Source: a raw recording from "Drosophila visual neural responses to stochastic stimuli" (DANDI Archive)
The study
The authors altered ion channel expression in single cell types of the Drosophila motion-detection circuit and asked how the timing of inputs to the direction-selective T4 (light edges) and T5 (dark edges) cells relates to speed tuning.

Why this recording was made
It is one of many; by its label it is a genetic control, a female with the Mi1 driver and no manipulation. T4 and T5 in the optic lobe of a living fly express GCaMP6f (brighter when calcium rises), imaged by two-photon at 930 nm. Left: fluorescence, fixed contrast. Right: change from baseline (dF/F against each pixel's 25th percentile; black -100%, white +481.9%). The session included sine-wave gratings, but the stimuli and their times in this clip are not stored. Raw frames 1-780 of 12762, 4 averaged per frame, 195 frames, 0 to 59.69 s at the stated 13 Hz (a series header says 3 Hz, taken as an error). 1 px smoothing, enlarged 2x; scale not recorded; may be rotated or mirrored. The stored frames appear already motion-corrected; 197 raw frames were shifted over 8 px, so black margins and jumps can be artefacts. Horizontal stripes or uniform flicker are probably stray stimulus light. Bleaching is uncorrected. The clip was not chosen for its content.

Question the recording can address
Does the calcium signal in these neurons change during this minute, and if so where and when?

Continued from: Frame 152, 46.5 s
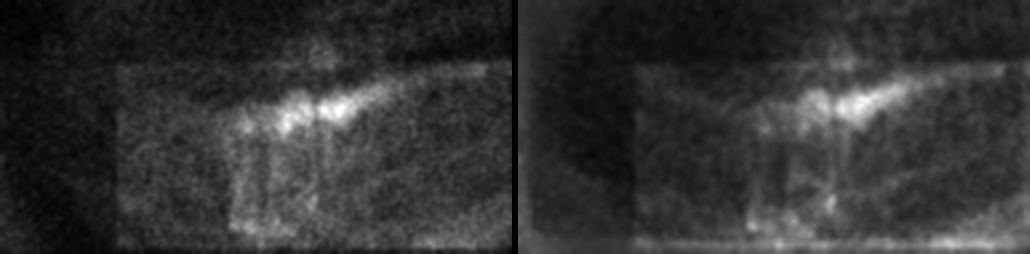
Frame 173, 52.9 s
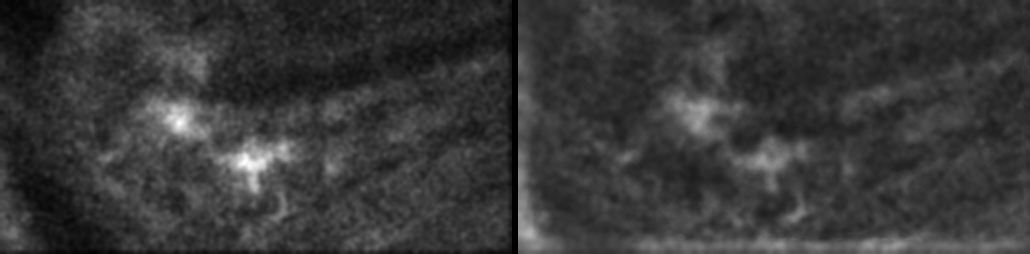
The raised T4/T5 signal moves past the arch and probably finishes its passage at the arbor's outer end. At 46.8 s it lies on both sides of the arch site; from 47.1 to 48.0 s the outer part of the lower band is raised while the border layer fades, and by 48.3 s the outer rim is brightest. Blur at 47.4 s softens this path, but the timing again matches other control flies. By 48.6 and 49.8 s the border layer is sharply resolved and still much weaker in both fluorescence and dF/F. Simple blur cannot explain that; calcium clearance after the passage can, though a different section could too. A forked process in the lower neuropil is bright at both those times and lost by 50.8 s, so the plane keeps changing.

Across the dark strip, a patch appears at 50.8 s, strengthens by 51.7 s and softens by 52.9 s, perhaps a brief local rise in a few terminals. At 52.9 s two compact clusters stand out, one with a stalk and a hooked neurite that were not resolved at 51.7 s. Other control flies stay quiet then. Focus, local calcium or both could produce these clusters.

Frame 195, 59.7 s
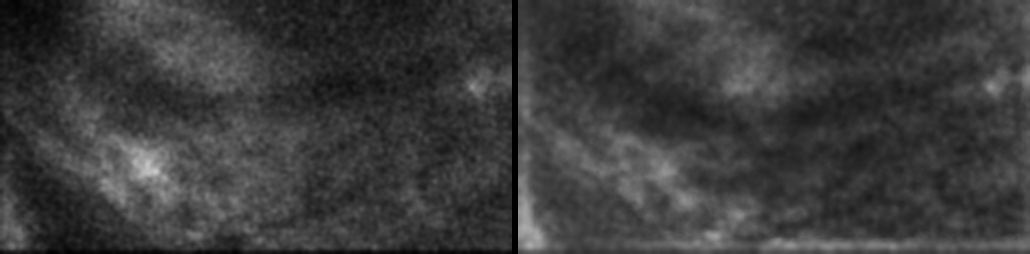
The T4/T5 arbor spends a few seconds near baseline, then brightens again in several places, so calcium activity is probably intermittent. By 54.2 s both clusters have dimmed sharply, although a forked process resembling the arch and stalk is still resolved nearby. Some of their brightness at 52.9 s was therefore probably calcium, now cleared, though the section may differ. Through 56.3 s dF/F stays low across most of the arbor, apart from a weak stretch of border layer at 55.1 s.

The border layer's far end brightens at 56.6 s, more of the layer follows by 57.2 s, and a site near the arch is strongest at 57.8 s. A compact cluster in the lower band joins by 58.2 s, and a patch across the strip by 59.1 s. Fluorescence and dF/F rise together, and four other control flies also brighten from about 57-58 s, so a new visual event is likely. Layering changes too, and by 59.7 s the border site is gone and the strip's outline blurred, so focus affects individual sites. The cluster is still bright, so the episode has not clearly ended. Across the minute, local calcium changes are very likely; the exact stimulus remains unproven.

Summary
T4 and T5 dendrites compare differently timed inputs from neighbouring points in space. Known work shows that preferred motion depolarises them, admits calcium and drives axon terminals in the lobula plate; GCaMP6f reports that calcium. Here the arbor starts near baseline at 0 s, then brightens in local patches, and more broadly from about 8 s. Four bright zones then cross the arbor, each in about 2.5-3.5 s. Two run inward from the outer end, mainly along the lower band, at 10.8-13.5 and 23.1-25.5 s. Two run the opposite way, mainly along the layer bordering the dark strip, at 32.3-35.4 and 44.9-48.3 s. Neighbouring columns probably gained and cleared calcium in turn as edges moved across the eye. Other changes, including the peak at 18.8 s, the clusters at 26-29.5 and 52.9 s, and the signal across the strip at 38.8-41.2 s, belong to this fly alone and may partly reflect brain movement. The arbor is quieter around 54-56 s, then brightens from 56.6 s; a lower-band cluster is still bright at 59.7 s.

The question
Yes: the calcium signal very probably changes, locally and in sequence. The four passages cover most of the arbor while the arch, where it can be followed, stays nearly fixed. Four other control flies become active in the same time windows, and most of their passages run in the same sense. Focus drift in one brain cannot explain that; a shared stimulus can. Background light in those flies rises around the first and third passages and falls around the second and fourth. Light edges driving T4 and dark edges driving T5 are therefore plausible, but this fly shows no clear light step and the stimulus log is missing. Individual sites remain uncertain because fine anatomy sharpens and softens in roughly alternate frames. At 18.8 and 21.8 s tissue is displaced toward the dark strip, so dF/F there is inflated.

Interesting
1. Direction and layer change together: inward passages (10.8-13.5, 23.1-25.5 s) peak deeper in the neuropil than the reverse ones (32.3-35.4, 44.9-48.3 s). In known anatomy, T4/T5 axons preferring opposite directions end in different lobula plate layers (PMC5582866). My confidence in a visual cause is high, and moderate for layer identity. Recover the stimulus log and map each layer with edges moving in four directions.

2. Passages in each direction may begin with a light edge and end with a dark one. Stray light in other flies suggests this (moderate to low confidence here). Repeat with T4- and T5-specific drivers: the first and third passages should survive in T4 alone, the second and fourth in T5 alone.

3. The brain rocks through focus: the arch blurs and returns nearly unchanged at 20.3-20.9 s, and sharpness alternates about 1.4 times a second as sampled, which four other flies do not show. The true rate could be faster. Rocking is highly likely; its source is unknown, perhaps muscle contractions or proboscis movement. Film the fly while imaging a calcium-insensitive red fluorophore. Signals seen only in this fly should vanish after red-channel correction if they are movement, and persist if they are calcium.

